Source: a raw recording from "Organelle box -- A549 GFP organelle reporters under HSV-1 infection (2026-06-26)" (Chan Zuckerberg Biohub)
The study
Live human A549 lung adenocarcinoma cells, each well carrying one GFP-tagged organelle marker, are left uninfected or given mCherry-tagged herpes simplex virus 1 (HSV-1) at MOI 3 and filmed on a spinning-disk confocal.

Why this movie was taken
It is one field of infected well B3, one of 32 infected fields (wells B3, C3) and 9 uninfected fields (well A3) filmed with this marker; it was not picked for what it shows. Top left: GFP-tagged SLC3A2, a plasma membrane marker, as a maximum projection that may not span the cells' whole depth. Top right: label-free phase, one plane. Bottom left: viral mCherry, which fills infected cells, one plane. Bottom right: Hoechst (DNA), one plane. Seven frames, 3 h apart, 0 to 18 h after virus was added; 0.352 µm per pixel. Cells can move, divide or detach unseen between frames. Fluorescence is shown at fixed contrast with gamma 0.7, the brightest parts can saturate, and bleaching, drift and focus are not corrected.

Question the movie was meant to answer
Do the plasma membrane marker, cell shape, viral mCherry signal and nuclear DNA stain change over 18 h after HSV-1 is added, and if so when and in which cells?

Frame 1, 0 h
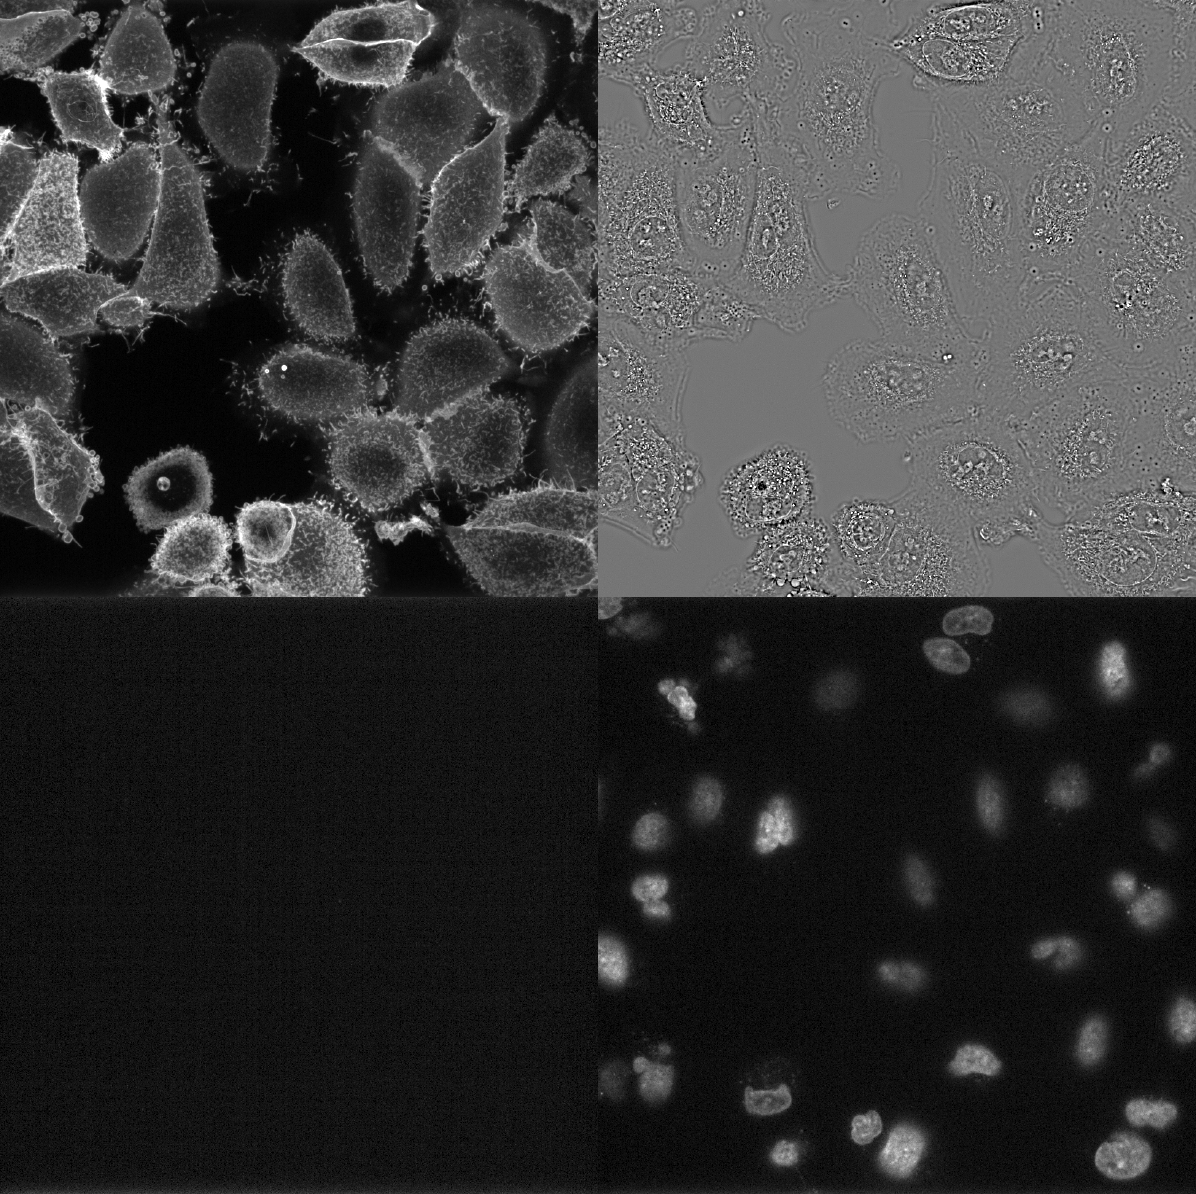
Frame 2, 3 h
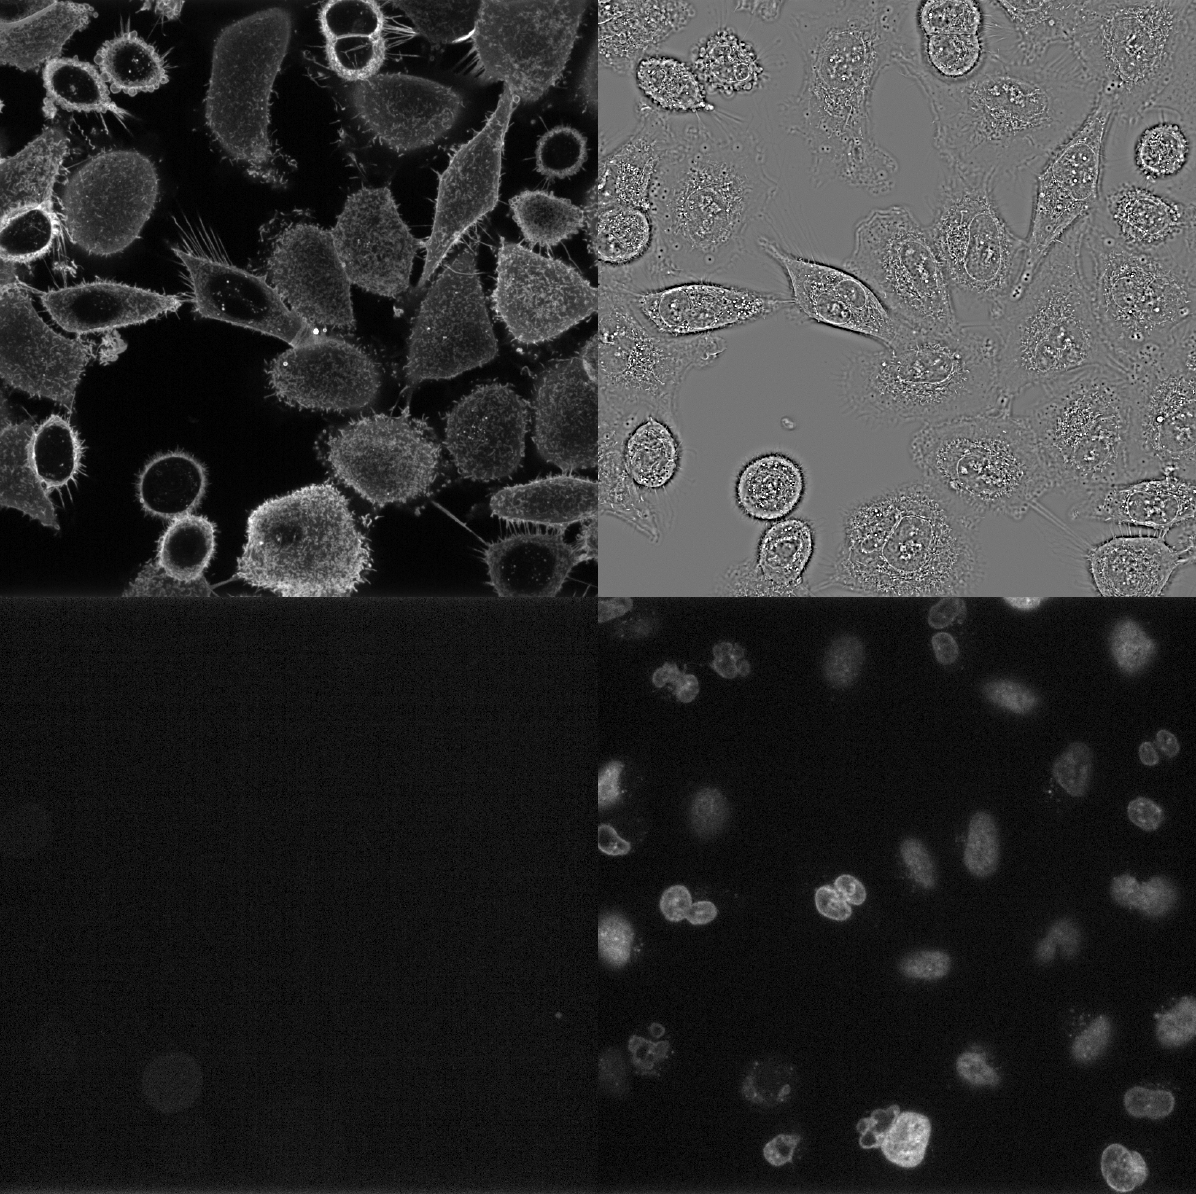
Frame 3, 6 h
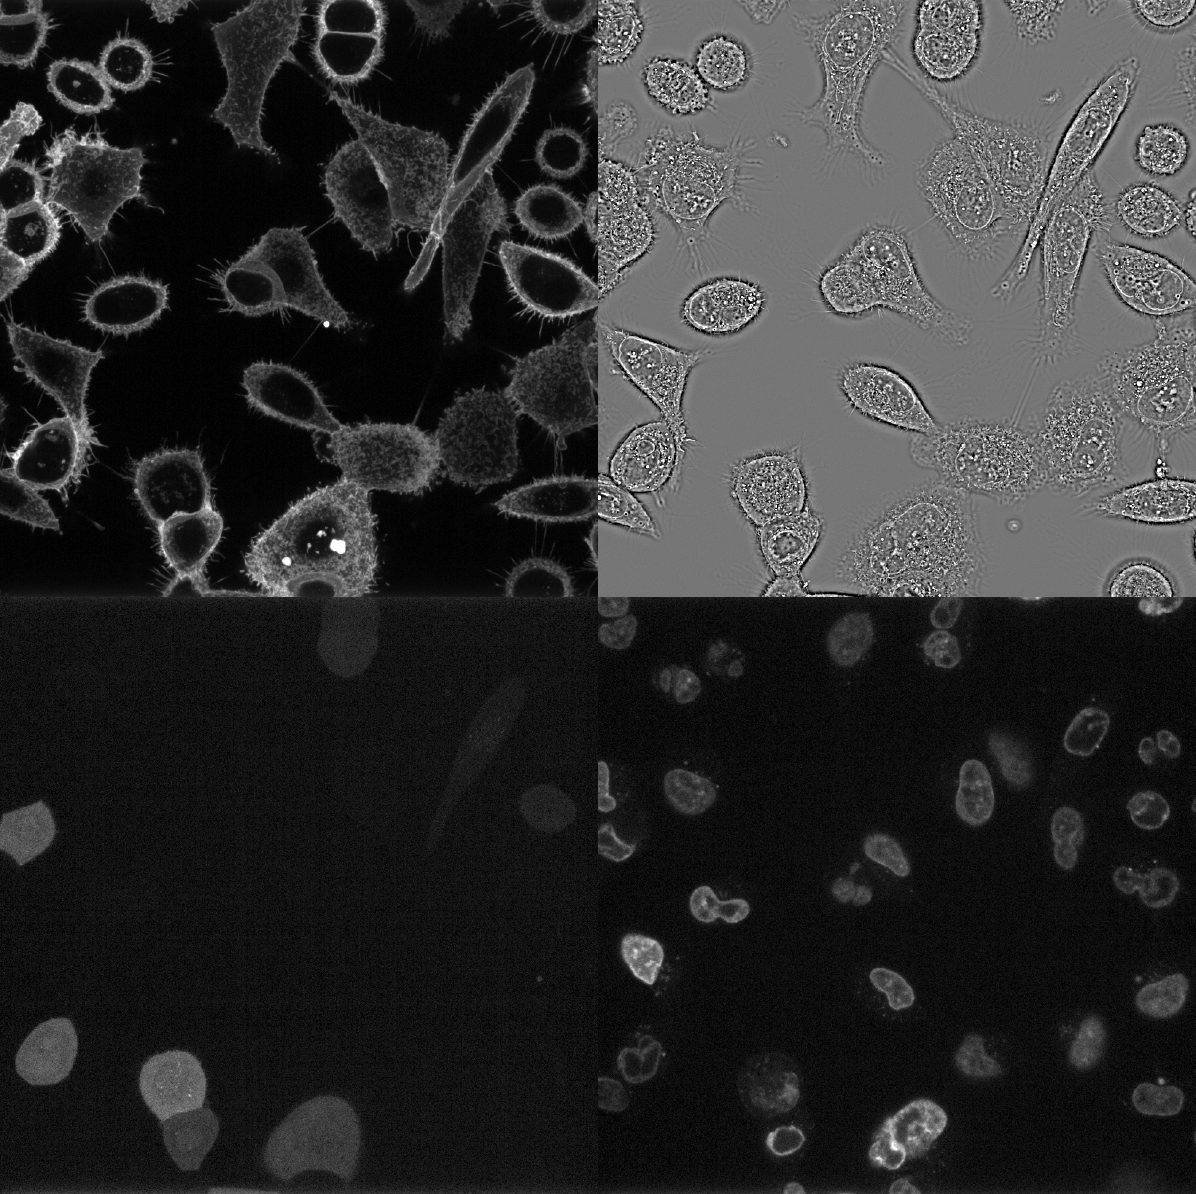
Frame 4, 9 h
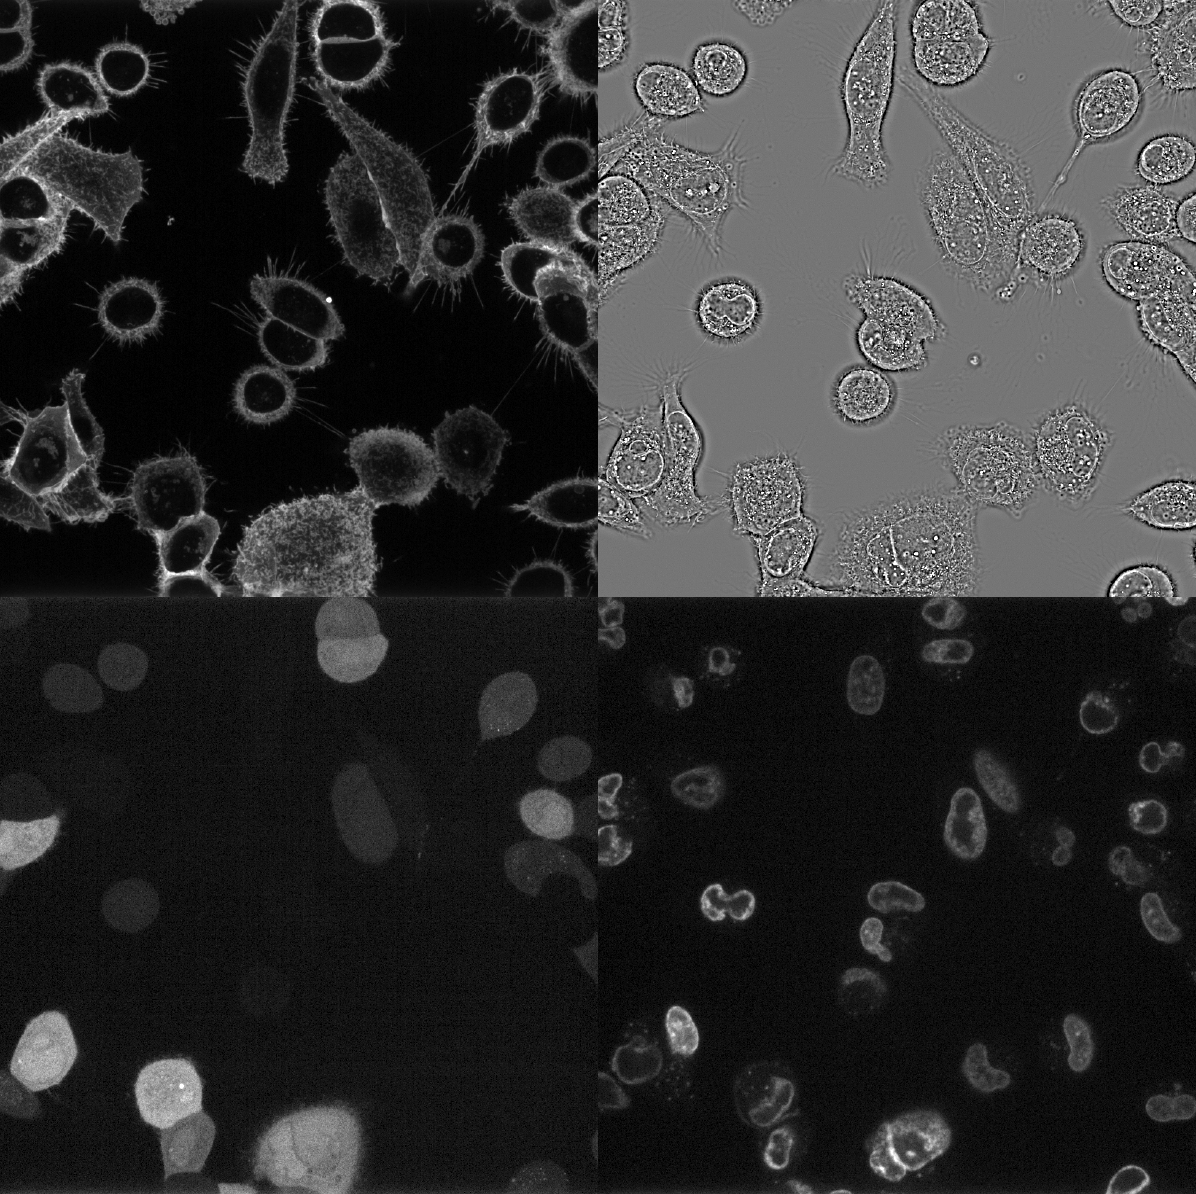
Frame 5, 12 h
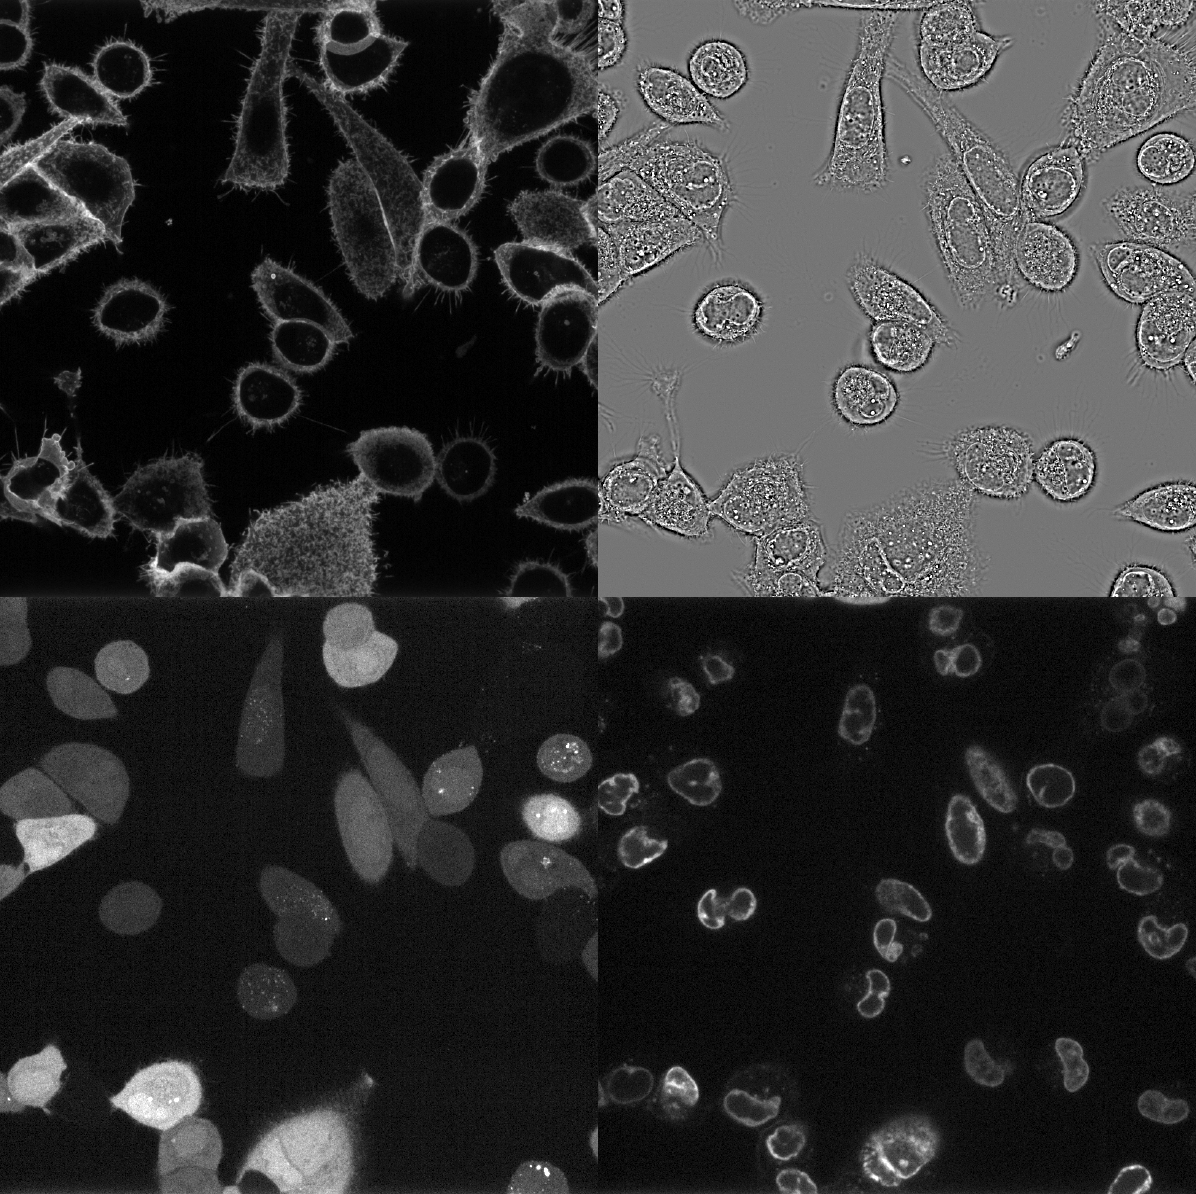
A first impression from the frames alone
Cells round up before viral reporter is detectable. Seen: by 3 h many flat cells have retracted to rounded or spindle shapes with SLC3A2-bearing fibres, but only one has clear mCherry. The ovoid and upper-left cells become positive by 9 h, and the right-hand lower cell rounds by 12 h while still dark. Known: incoming tegument proteins and immediate-early products can act before a late or slowly maturing reporter is visible, and infected cells can release signals. Inference: either incoming virus or a signal from neighbours triggers contraction before the reporter appears. The lower-pair cell rounds about 6 h before its first faint signal, which is long for maturation delay alone.

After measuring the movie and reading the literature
Some cells round up before virus reporter shows
After herpes virus was added, 9 of 15 hand-followed lung cells were seen pulled in or rounded while the virus's red reporter was still at background and turned red in a later frame; whether the virus inside each cell caused this is untested.

The tests that would show cause (matched mock, inactivated virus, conditioned inoculum, an immediate-early marker) cannot be run on these movies. What can be checked is order: do A549 cells contract before the HSV-1 mCherry reporter is seen?

Of 15 hand-picked cells in the main field, 9 were seen contracted while dark and turned red in a later frame; 4 changed within a single 3 h interval, 2 were contracted at 0 h, and none showed the reporter first. The automatic counts do include a few flat, red cells (about 6 of 41 positives at 9 h), so the order is common rather than a rule.

The floor for mCherry is about 2 grey levels. Both upper-left cells and a right-edge cell are contracted at 3 h, at background through 6 h and clearly red at 9 h. The ovoid is barely red at 6 h. At least four cells, not one, were red at 3 h. The lower-pair cell contracts gradually and is marginal at 15 h, so the first reader's 6 h lag is not secure. The longest lag is a lower-right spindle, dark through 12 h after contracting by 3-6 h.

Pooled over three infected fields from two wells, 23 of 68 dark cells were contracted at 3 h and 30 of 51 at 6 h. Two uninfected fields from one well show only occasional round, mitotic-looking cells.

One-plane mCherry should favour red signal in thick round cells. Display compression could still hide faint mCherry and so lengthen the lags, and a truncated GFP projection makes tall cells look like rings. Neither creates the loss of footprint and the retraction fibres.

Ordinary early infection is the likeliest cause: about 71 of 72 nuclei are positive by 18 h, reporter onset is known to be staggered, and stress-fibre change before a late mCherry signal is published. This is inference. Early contraction did not significantly predict early reporter onset (p=0.15). Contracted dark cells were not nearer positive cells, but that test is weak. Six of 75 cells were already contracted at 0 h in infected fields against none of 35 in controls, so handling remains a live rival. Another study ties rounding to late protein synthesis, which fits poorly with 3 h. The mCherry promoter is not stated, so no viral stage can be assigned.

The order is real and repeats. As biology it is mainly an A549 case of known early cytopathic change; the single long-lag cell is a lead, not a finding.

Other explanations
1. Well-level handling or inoculum fluid (about 17%). For: no documented matched mock; one control well; 6 of 75 cells already contracted at 0 h in infected fields v 0 of 35. Against: contraction is progressive through 12 h and does not reverse. Not excluded.

2. Diffusible signal from inoculum or infected neighbours, with late cells (D, Q) infected in a second round (about 15%). For: D and Q report at 15-18 h. Against: contracted and flat dark cells lie equally far from the nearest positive (72 v 76 µm at 3 h, two fields only because the third had no positive; 43 v 47 µm at 6 h). This is a weak test: no p-value, field edges cut off neighbours, and a well-mixed signal leaves no distance pattern.

3. Imaging or detection (about 5%). mCherry is one plane, 8-bit, gamma-compressed and clipped at black; raw data could show fainter signal and shorten the lags. GFP is a maximum projection that may not span the cell, so a tall cell looks like a ring; phase SD depends on focus. These cannot create the loss of cell footprint and the retraction fibres seen, and one-plane mCherry should favour detection in thick round cells.

4. Mitosis or other (about 3%): named cells keep interphase-looking nuclei and stay contracted for hours.

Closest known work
Nearest: PMC7948757 (opened at keyword passages). eYFP-ICP0/gC-mCherry HSV-1 in human foreskin fibroblasts: stress-fibre change begins at stage 2, before gC-mCherry; cells usually start rounding at stage 3, as that late reporter appears. Same: shape change starts around or before late mCherry. Differs: ICP0 was visible there, fibroblasts, staged images. Left as new: live A549 cells followed singly, contraction seen before the reporter in 9 of 15, and one cell dark for 6-15 h.

PMC5671993 (opened at passages): immediate-early-promoter mCherry HSV-1 in Vero cells; onset varies by more than 3 h. Same: staggered reporter. Passages do not cover rounding.

PMC10317221 (opened at passages): rounding is classical HSV-1 effect; virus lacking VP22 gives GFP-positive cells that do not round, and rounding is linked to late translation. This fits poorly with rounding by 3 h.

PMC10385634 (opened at passages): ICP4-Rap1b cytoskeletal change, Rap1b up at 6 h. PMC2882321 (opened; only abstract informative): ICP0 dismantles microtubules in the early phase. Candidate mechanisms only.

PMC10374626 (opened at passages): smaller, rounder cells had higher viral expression, a fixed-time comparison.

PMC5850386 (review) and PMC5676043, opened at passages: no contraction-before-reporter found there. PMC11496782 (opened): Japanese encephalitis virus, not comparable.

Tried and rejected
Distance to positive neighbours: no difference, weak test. Hidden mCherry in contracted dark cells as a group: none above flat dark cells. 3 h contraction v reporter onset: rho -0.40, p=0.15, n=14 hand-picked. Hoechst rim/core: A (0.50, 0.57, 0.39, 0.47, 0.50, 0.73 at 3-18 h) and B are not steady; confounded by focus.

GFP coverage: 0.60 to 0.42 (main) and 0.64 to 0.52 (C3) from 0 to 3 h, but 0.51 to 0.50 in field_B_3_1, so no early fall there. Controls jump from 0.39 to 0.72 and 0.49 to 0.69 between 3 and 6 h as GFP background also lifts, so coverage is not used as proof. A fixed-threshold foreground filled the control frames by 18 h. One control nucleus of 28 was falsely scored mCherry-positive at 15 h. The 42 phase cutoff was chosen by eye; counts at 45 and 48 are given.

